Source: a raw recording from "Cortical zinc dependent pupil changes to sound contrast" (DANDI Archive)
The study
Awake head-fixed mice hear random chords of equal mean level but low or high contrast (narrow or wide spread of sound levels) while auditory cortex is imaged and the pupil filmed. The authors ask whether contrast changes pupil diameter and whether this depends on synaptic zinc, using the chelator ZX1, ACSF vehicle and ZnT3 knockout mice.

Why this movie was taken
It is one trial of many, not chosen for what it shows, from a wild-type C57BL/6J female (AA0322, 50 days old) at baseline, before vehicle infusion. Two-photon imaging of right auditory cortex; viral GCaMP6f (CaMKII promoter, mainly excitatory neurons) brightens as calcium rises. Left: fluorescence. Right: dF/F against each pixel's 25th percentile in the clip, black -4.4% to white +149.6%; field-wide mottling there can be depth shift. 5 frames/s, 170 frames, 0 to 33.8 s. No sound 0-4 s; high contrast (40-70 dB) 4-14 s; low contrast (50-60 dB) 14-24 s; then no sound. Motion-corrected by the authors, smoothed over three frames, border cropped. Scale not recorded; the picture may be rotated or mirrored; no pupil trace is given.

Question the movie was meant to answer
Does activity in the imaged field change during the trial, where and when, and does any change relate to sound or its contrast?

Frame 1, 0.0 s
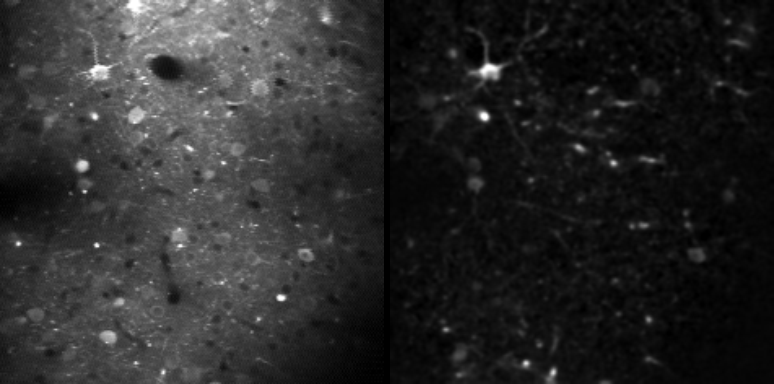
The system is a patch of auditory cortex in an awake mouse, where mainly excitatory neurons carry GCaMP6f. Round cell bodies, some ring-like because the sensor is largely kept out of the nucleus, sit in a felt of dendrites and axons, while blood vessels and unlabelled cells stay dark. When a neuron fires, voltage-gated channels admit calcium and GCaMP6f brightens within tens to hundreds of milliseconds, then fades more slowly, so the signal reports recent spiking indirectly. Other work shows that auditory cortical neurons adjust their gain to sound contrast, and that zinc released with glutamate from ZnT3-loaded vesicles modulates their responses. This trial tests the intact circuit, before any infusion, with high- and then low-contrast chords.

No sound is playing yet, but the cortex is not silent. One neuron is far above its own baseline, and its calcium signal extends from the soma into several dendrites, as expected if spikes are spreading back into them. A compact spot nearby and scattered short neurite segments are also raised, and two somata are modestly so; most cells remain near baseline. This sparse pattern probably reflects spontaneous activity, although a small depth shift could brighten some of the fine processes.

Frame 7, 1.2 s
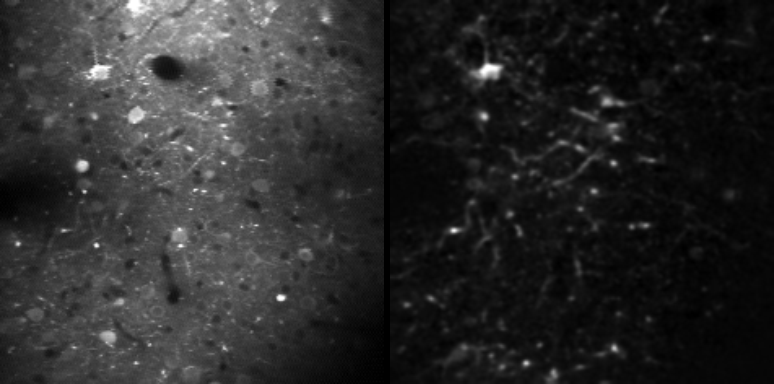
Still in silence, the field takes on a new pattern of raised signal, mostly in fine processes rather than cell bodies. Between about 0.8 and 1.2 s, two long, curving neurites in the middle of the field brighten along much of their length, and branched processes appear beyond the two modestly raised somata. Earlier, from 0.2 to 0.4 s, a soma-like spot with a short process had brightened and stayed up. If this is calcium, the likely source is spikes invading dendrites of neurons whose somata lie outside the plane, or local dendritic events.

Tissue movement in depth is a strong alternative: as these processes emerge, some dendrites of the brightest neuron and several dim somata fade, and a dark vessel near the field's edge becomes clearer. The brightest neuron's soma remains high throughout, so its elevated calcium probably persists. None of this can be a response to the chords, which have not begun.

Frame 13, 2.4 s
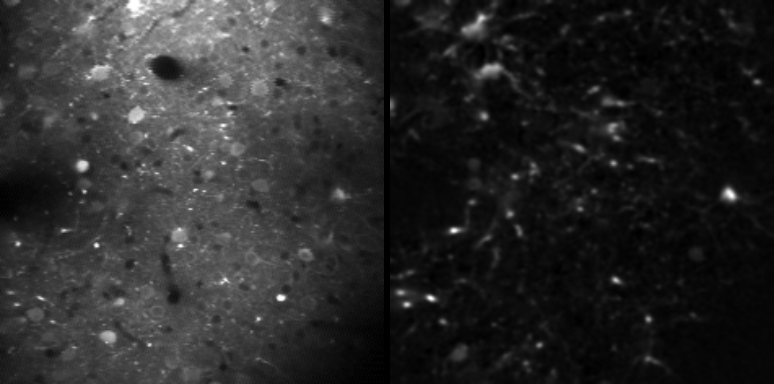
Activity passes from one set of cells to another while the mouse is still in silence. The brightest neuron is recovering: its soma dims steadily from 1.2 to 2.4 s in both fluorescence and dF/F, as expected if spiking has slowed and pumps and buffers are clearing calcium faster than it enters. The two long neurites hold until about 1.4 s, then fade over roughly a second, a time course that suits decay of a GCaMP6f transient.

Meanwhile a distant neuron, barely above baseline at 1.2 s, climbs from about 1.6 s to become the strongest somatic signal by 2.4 s, probably through repeated spikes whose calcium adds up. A neuron beside the brightest one also rises, less strongly, and a small cluster of puncta peaks near 2.0 s. These staggered rises and falls favour separate spontaneous events over a single depth shift, although tissue movement may still contribute to the fine processes.

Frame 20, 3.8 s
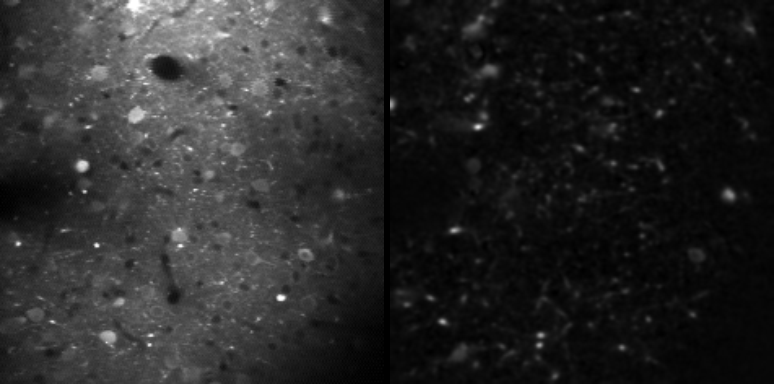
The spontaneous episode is winding down before the chords begin. The distant neuron stays high until about 2.8 s, then loses signal steadily to 3.8 s, and the two active somata near the large dark vessel also dim, as expected if spiking has slowed and calcium is being cleared. A long dendrite leaving one of these somata nearly disappears by 3.2 s while the soma remains raised. Thin dendrites probably clear calcium faster because they have more membrane per volume, but many fine processes fade across the field between 2.8 and 3.4 s, so a shift in depth may contribute.

A few structures run against this decline. A cell or process cut off by the border of the field goes from near baseline at 2.0 s to about double its resting fluorescence by 3.0 s, then decays, so at least one new strong event starts while the rest recover. A branched process far from these cells is strong until 2.8 s, then fades. A compact spot, probably a bouton or dendrite segment, appears by 2.6 s and is strongest at 3.8 s, and one ring-shaped soma rises slightly. All began rising in silence, although smoothing could let the first moment of sound touch the last frame.

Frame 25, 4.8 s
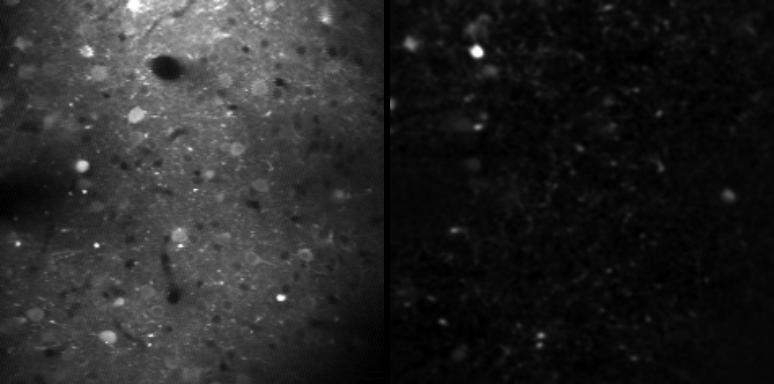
Two neurons raise their calcium almost together just as the high-contrast chords begin, the first candidates for a sound response. One, near the large dark vessel, goes from baseline at 3.8 s to bright by 4.2 s and is still very high at 4.8 s, suggesting repeated spikes. A neighbour rises on the same schedule but peaks near 4.2 s and then fades, more like a brief burst at onset. Thin processes near both somata, including a long one beside the brighter cell, show up at 4.2 s and then dim, as expected if spikes briefly invaded neurites, though its connection to that soma is unclear.

Chords probably drove both cells through thalamic and local excitation, but silence produced comparable events, so one coincidence cannot prove it. Most other cells do not join in: the distant neuron and the ring-shaped soma decline, and fine processes fade widely, perhaps partly from a depth shift. Nothing here yet isolates contrast from sound onset.

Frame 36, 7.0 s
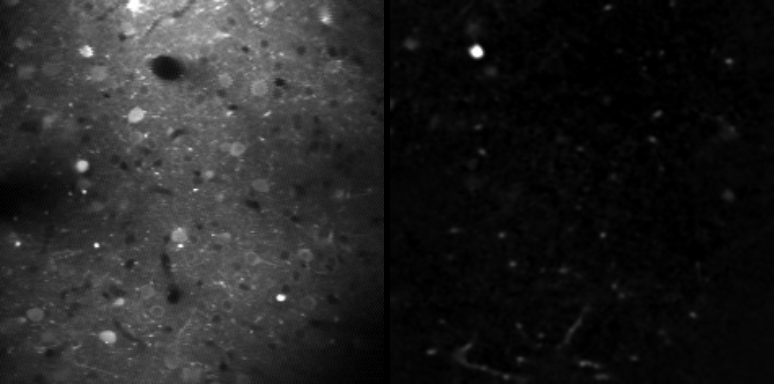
The high-contrast chords continue, and the neuron near the large vessel takes in calcium again while its neighbour and the distant neuron keep losing it. Its dF/F stays at the top of the scale, but its raw fluorescence dips to about 5.2 s, climbs to a new and higher peak near 6.2 s, and is falling again by 7.0 s. Nearby resting somata do not follow this course. The second rise points to another bout of spikes rather than slow clearance after one onset burst.

The rest of the field becomes unusually quiet. About 0.3% of it is more than 30% above baseline between 5 and 7 s, against about 2.4% between 1 and 2 s. That decline began in silence, before 4 s, so it cannot simply be suppression by sound.

A modest wave of signal comes from neurites. From 6.0 to 6.2 s, the long process beside this neuron is raised and other neurites appear across the field. Most fade by 7.0 s, whereas a branched, dendrite-like process and an oblique one far from the vessel are still clear. Staggered decay suits separate calcium events, perhaps spikes invading dendrites, and a small depth shift could contribute. This wave starts 2 s into unchanged contrast, so it is not an onset response.

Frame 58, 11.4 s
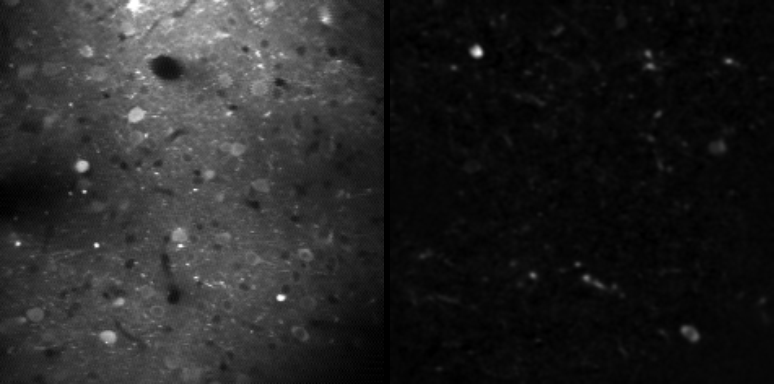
Two previously quiet neurons fire in turn during the unchanged high-contrast chords. One is near baseline at 9.2 s and bright by 10.0 s, with a long neurite running toward its soma; the second lights up by 10.6 s with its own branching processes. By 11.4 s both somata have dimmed and these neurites have nearly vanished. That sequence suggests brief bursts whose spikes invaded dendrites, which then cleared calcium faster than the somata. Both keep dark nuclei, and their separate timing with little change in neighbouring somata argues against a depth shift as the main cause.

These events come about 6 s after onset, so they do not mark a contrast change. Particular chords may have matched each cell's tuning, but spontaneous firing remains possible.

The neuron near the large vessel adds another bout of calcium entry before it declines: its raw fluorescence recovers from about 7.4 s to a peak near 8.0 s, then falls by roughly 40% to 10.8 s, so its firing has probably slowed through adaptation or changing input. Elsewhere, paired puncta, perhaps boutons or dendrite segments, peak near 8.4 s and then fade.

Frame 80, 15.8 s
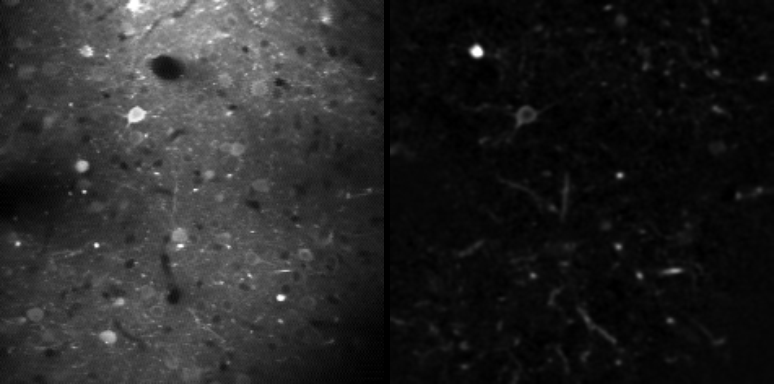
The switch to low contrast at 14.0 s does not set off a field-wide response. A ring-shaped soma beyond the large vessel is already raised at 13.6 s, in the last high-contrast chords, peaks at about the switch, is still high at 14.4 s and is fading by 15.0 s, so its transient spans the switch rather than following it. Branched neurites and a bright segment also light up at 13.6 s and mostly fade. Another set of neurites is raised at 14.4 and 15.0 s.

The neuron that became active at sound onset fires in fresh bouts. After its earlier decline, its raw fluorescence climbs from about 11.8 s to a peak near 13.2 s, almost as high as before, falls until 14.6 s, and rises again to 15.2 s. The first bout comes entirely within high contrast, so the smaller one, beginning 0.6-0.8 s after the switch, need not be caused by it.

A different neuron near the vessel becomes active between 15.4 and 15.8 s. Calcium rises in its cytoplasm and in several dendrites, which suggests fresh spikes spreading back from the soma. Separate neurites appear across the field at the same time, so a small depth shift may contribute. This comes more than 1 s after the switch, and similar waves occurred during constant contrast and silence.

The late-firing ring-shaped soma has returned to near baseline.

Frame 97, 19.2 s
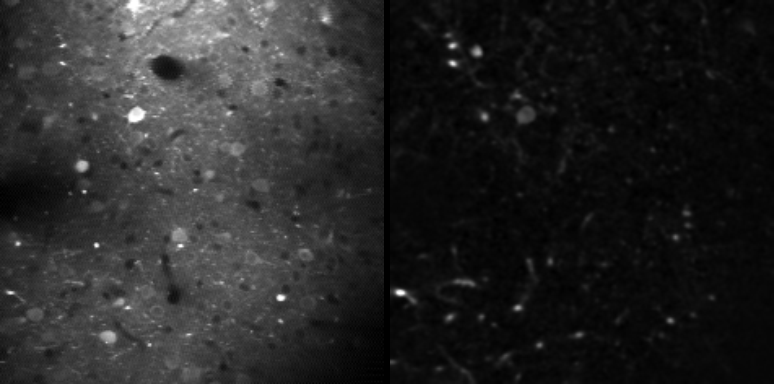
During unchanged low contrast, activity again passes between small sets of structures. In the neuron that had just become active near the vessel, dendrites stay raised to 16.4 s and have mostly faded by 17.6 s, while the soma stays elevated. Its signal changes from a ring to a filled disc, probably because calcium entering the nucleus clears slowly, though a depth shift bringing cytoplasm into the nuclear area could look similar. The ring-shaped soma that was active around the switch also fires again briefly, near 16.8 s.

The neuron active since sound onset shows small renewed rises near 16.6 and 18.2 s, then falls steeply and drops below the dF/F ceiling by 19.2 s. Its spiking has probably slowed, about 5 s after the switch and without a clear link to it.

The neurites raised at 15.8 s fade by 17.0 s. Beaded clusters follow: one far from the vessel peaks around 17.6-18.0 s, another beside the two active neurons is strongest near 18.6 s, and a third appears elsewhere by 19.2 s. These may be boutons or dendrite segments crossing the plane. Their staggered timing favours separate local events, with depth movement possibly contributing.

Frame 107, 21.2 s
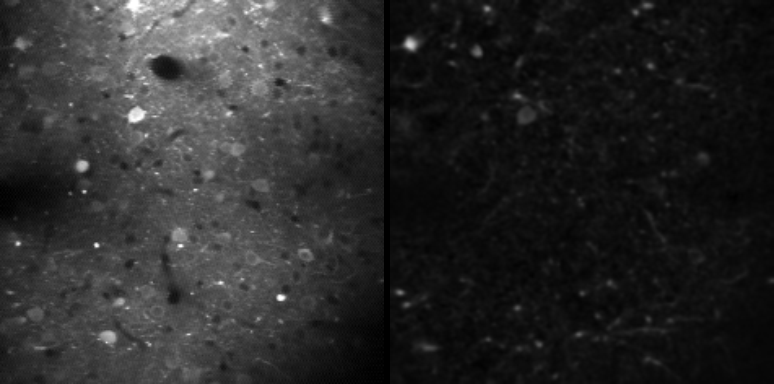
Two widely separated neurons begin brief transients between 19.8 and 20.2 s, about 6 s into unchanged low contrast. One, at the field's edge beyond the large vessel, is the neighbour that rose and faded at sound onset. It goes from baseline to a soma even brighter than then, with several radiating dendrites, peaking near 20.4 s, as expected if a burst of spikes spread back into them. Its dendrites have faded by 21.2 s while the soma is only dimmer, again suggesting faster clearance in thin processes. A strong event in mid-chords shows that this cell does not need a sound onset to fire, which weakens its onset rise as evidence for a sound response.

The other neuron, across the field, dims by 20.6 s and is almost at baseline by 21.2 s, so it probably fired fewer spikes. Shared input could explain their near-coincidence, but neither follows the contrast switch.

Nearby raised somata barely change as the edge neuron lights up, which argues against a depth shift as its cause. The larger one, beside the vessel, is losing calcium slowly.

The paired puncta near the vessel-side neurons fade smoothly through the interval, halving in about 1.2 s, as calcium clearance would. A curved neurite rises from 19.6 s and is gone by 20.8 s. A long process emerges elsewhere at 21.2 s; these could be local events or depth movement.

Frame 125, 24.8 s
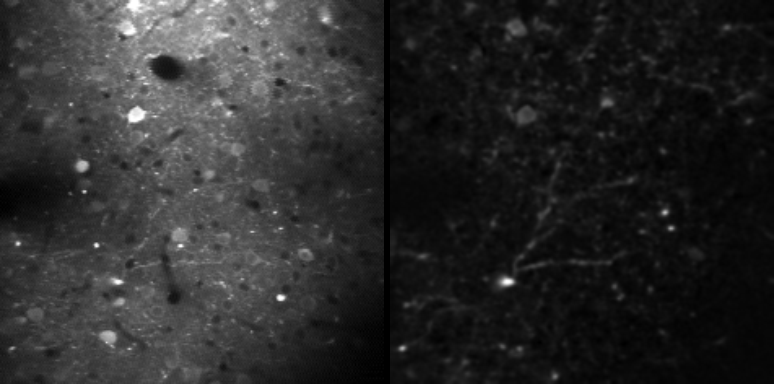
A dendritic tree lights up as the low-contrast chords end. Absent at 23.6 s, it is clear by 24.2 s as long branches fanning out from near a very bright, compact spot, and it is still raised at 24.8 s, when another branch stands out more. The spot looks too small for most somata here, so it may be an apical trunk crossing the plane, with spikes or a dendritic calcium event spreading calcium into its branches. Resting somata and dark unlabelled cells keep steady contrast, which favours calcium over a large depth shift. The spot's rise begins within about one frame of sound stopping at 24.0 s. Offset responses are common in the auditory cortex of awake mice (PMC13725235), so this is a real candidate, but one event cannot show it.

Other activity began during the chords. A ring-shaped soma far from the vessel peaks near 22.6 s. The neuron first active at sound onset, which had been recovering, rises again from 22.2 to 22.8 s, a modest new bout in unchanged low contrast. Branched neurites across the field light up near 23.0-23.6 s; these events then fade. A soma close to the large vessel rises from about 23.4 s, before sound offset, and peaks near 24.0 s. The large neuron beside the vessel gains a little calcium from about 23.4 s. The edge neuron has nearly recovered by 24.8 s.

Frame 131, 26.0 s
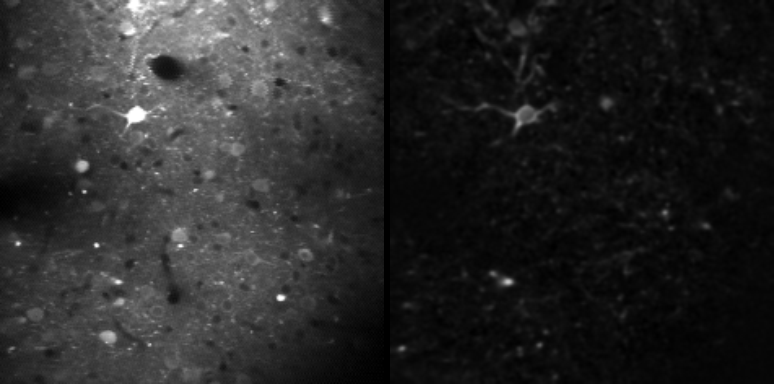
A large neuron beside the vessel, still carrying raised calcium, appears to fire again in silence. Its soma changes little until 25.0 s, then brightens as several dendrites emerge at 25.2 s; they are clear by 25.4 s, strongest near 25.6-25.8 s and still raised at 26.0 s. Fresh spikes probably spread back from the soma. From about 25.4 s the interior of this soma reaches the ceiling of the recording, so the dendrites, not the soma, show the size and decay of the event, and the brighter rim cannot tell whether the nucleus lagged behind the cytoplasm. Forked processes between this cell and another raised soma emerge from 25.4 s, but their parent cell is unclear.

The earlier dendritic tree meanwhile loses calcium, its branches almost gone by 25.6 s while the compact spot dims more slowly, as a thicker trunk would. Other neurites appear around 25.0-25.4 s and fade, and the paired puncta dim. This exchange of fine processes could include a small depth shift, though unsaturated somata nearby stay steady. The new activity begins over 1 s after sound offset, so it resembles earlier spontaneous events more than a prompt offset response.

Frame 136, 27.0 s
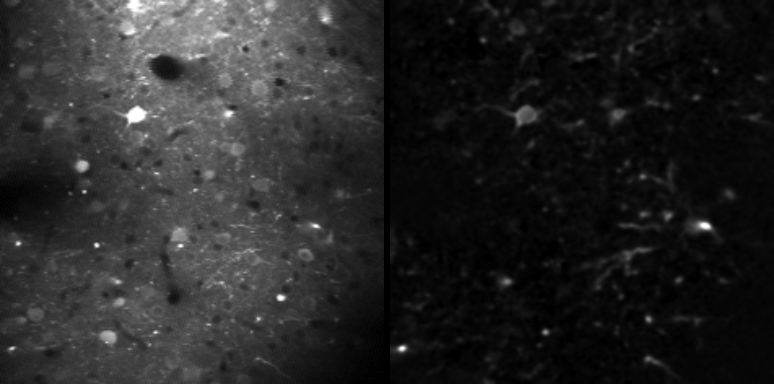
A dendritic arbor takes in calcium in silence, just over 2 s after the chords ended. A compact spot, faint at 26.0 s, is bright by 26.2 s, and branches converging on it from several directions are strongest around 26.4-26.6 s. They dim together by 27.0 s while the spot stays high. This shared timing probably reflects spikes or a dendritic calcium event in one neuron. The glow around the spot suggests a thick trunk or an out-of-focus soma, although gaps prevent tracing every branch to it. It resembles the arbor seen near 24.2 s in form, but it lies about half a field away, with different branches, and the earlier spot is still dimming at its own site. It is therefore probably a different neuron, and it shows that such an event can also occur well after sound offset.

The large neuron beside the vessel recovers: most of its dendrites fade. The forked processes nearby also disappear. Beyond it, one round soma fades gradually as an adjacent cell rises from 26.6 s. Their unhurried, overlapping time courses suit separate calcium transients. Scattered new neurites and puncta could include a small depth shift, but the arbor's coordinated rise favours calcium.

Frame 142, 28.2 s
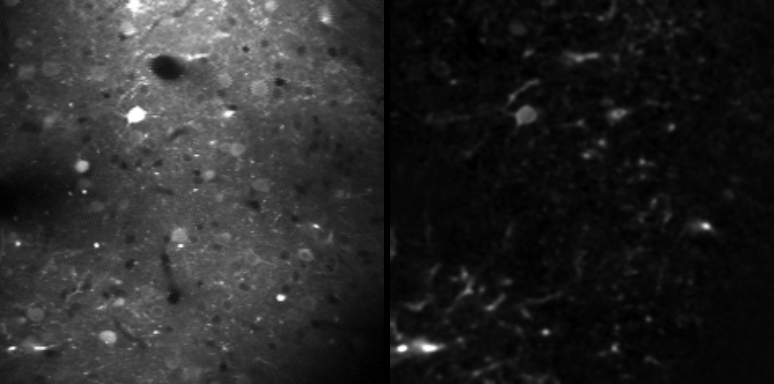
A third dendritic arbor takes in calcium at another site, about 4 s into the silence after the chords. An elongated structure beside an already bright compact spot is faintly raised at 27.8 s and very bright by 28.2 s, while branches spread across the surrounding tissue and strengthen on the same schedule. This joint rise probably reflects spikes or a dendritic calcium event in one neuron, with the elongated structure as its trunk, although gaps leave the connections unproven. Nearby unsaturated somata keep steady fluorescence, so a depth shift is unlikely to be the main cause. With no sound change near its start, this event is most likely spontaneous, and it shows that such arbor-wide signals need no acoustic trigger at that moment.

The previous arbor recovers: its branches have largely gone by 27.6 s, while its compact spot dims more slowly, again fitting faster clearance in thin processes. The large neuron beside the vessel loses its remaining dendritic signal; its soma is still raised.

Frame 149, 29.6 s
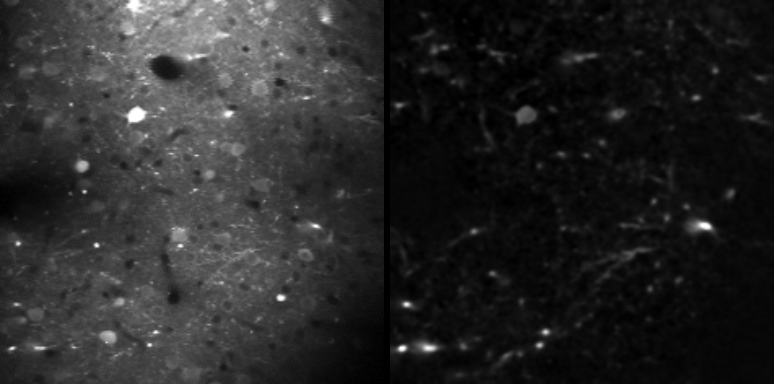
The arbor that took in calcium at 28.2 s now recovers: its branches dim together through 28.8 s and are nearly gone by 29.4 s, while the elongated trunk loses signal more slowly, again fitting faster clearance in thin processes. Near the large vessel, a ring-shaped soma brightens at 28.4 s, peaks around 28.6 s and fades by 29.2 s. Its dark nucleus and quick decay suggest a brief burst of few spikes, in unchanged silence.

From 29.2 s the arbor that first lit up near 26.2 s fires again. Its compact spot, which had decayed to about half its peak, regains its full signal by 29.4-29.6 s, and the same fan of long neurites strengthens with it. The close match of the two patterns supports one neuron repeating an arbor-wide calcium event. Other neurites and puncta emerge across the field at about the same time, and a process beside the large raised soma gives way to another. Unlabelled cells keep their contrast, so any depth shift is small, and shared input to several neurons is another possibility. Starting over 5 s after sound ended, this wave is probably not an offset response.

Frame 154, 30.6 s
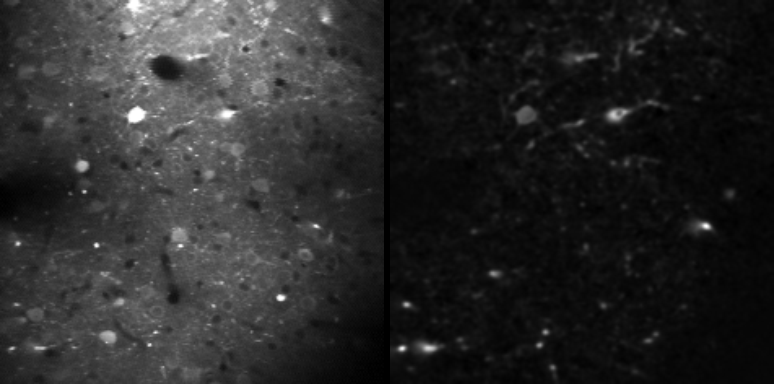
A neuron neighbouring the large raised soma becomes active again in silence, about 6 s after the chords ended. Its soma, already modestly raised at 29.6 s, brightens steadily from 29.8 s to 30.4-30.6 s around a dark nucleus, as expected if new calcium enters the cytoplasm before much reaches the nucleus. A dendrite leaving one side strengthens on the same schedule, and an aligned process on the other side, separated by a short gap, is probably another. The gradual build-up over several frames suggests repeated spikes spreading back from the soma, though smoothing softens the onset. Resting somata well below the recording ceiling stay steady, so a depth shift is unlikely to be the main cause; the large soma beside it is too close to that ceiling to serve as a check.

The fan of neurites across the field is nearly gone by 30.0 s, while its bright compact spot dims more slowly. Branched processes emerge beyond the active neuron from about 30.0 s, perhaps other dendrites. This exchange could include depth movement. With no sound change nearby in time, the firing is probably spontaneous.

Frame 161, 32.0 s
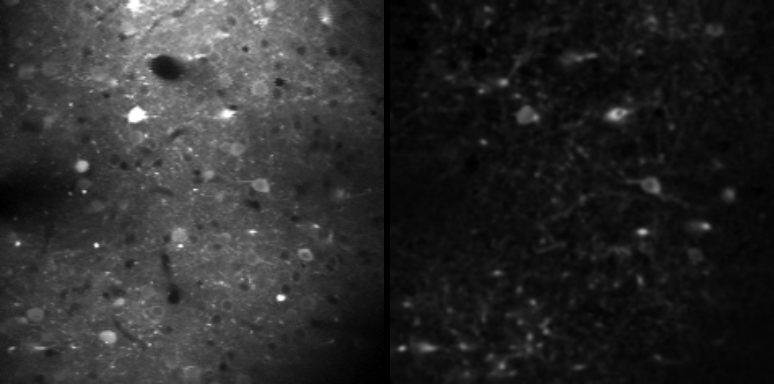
A quiet neuron becomes active about 7 s after the chords ended, probably spontaneously. Its soma, near baseline at 30.8 s, rises from 31.0 s, is clear by 31.6 s and stays raised at 32.0 s as a ring around a darker nucleus. A short dendrite on one side and a thinner process on the other strengthen with it, as expected if a few spikes spread back from the soma.

The neuropil around it brightens as well. From 31.2 to 31.8 s fine processes and puncta build up across the field, most densely far from the large vessel. A depth shift was the natural suspicion, but dark unlabelled cells and vessels keep their contrast and resting somata hardly change, so a large one is unlikely. The gradual rise suits calcium in many axons and dendrites, perhaps from shared input or a change in arousal, although a small shift could still alter the thinnest processes. A second, faint ring-shaped soma rises from 31.4 s; it has been visible in fluorescence all along, so it probably gained calcium rather than entering the plane. The paired puncta decay smoothly rather than vanish.

The previously active neuron loses its dendritic signal by 31.6-32.0 s but keeps a bright soma, which fits faster dendritic clearance.

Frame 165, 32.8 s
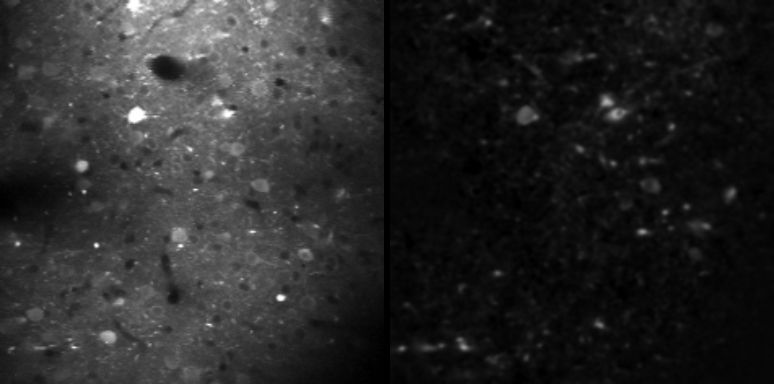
The neuron that became active near 31 s now recovers in continued silence. Its short dendrite and the thinner process opposite fade by about 32.4 s, while its soma dims steadily but is still raised at 32.8 s, as expected if spiking has stopped and thin processes clear calcium first. The darker nucleus becomes less distinct as the rim dims, which fits slower nuclear clearance.

The fine processes and puncta that built up across the field by 31.8 s also fade, losing about half to two-thirds of their signal by 32.8 s, most clearly far from the large vessel. A smooth loss over about a second suits decay of GCaMP6f transients after a shared burst of neuropil activity. A depth shift would more likely reverse quickly and alter the dark unlabelled cells, which do not change noticeably, though a small one cannot be excluded.

A compact structure beside the earlier-firing neuron rises by 32.6 s and is bright by 32.8 s. The same spot lit up in the first second of the movie and again near 21.6 and 25.2 s, so it is probably a resident small soma or dendrite taking in calcium again, not tissue entering the plane.

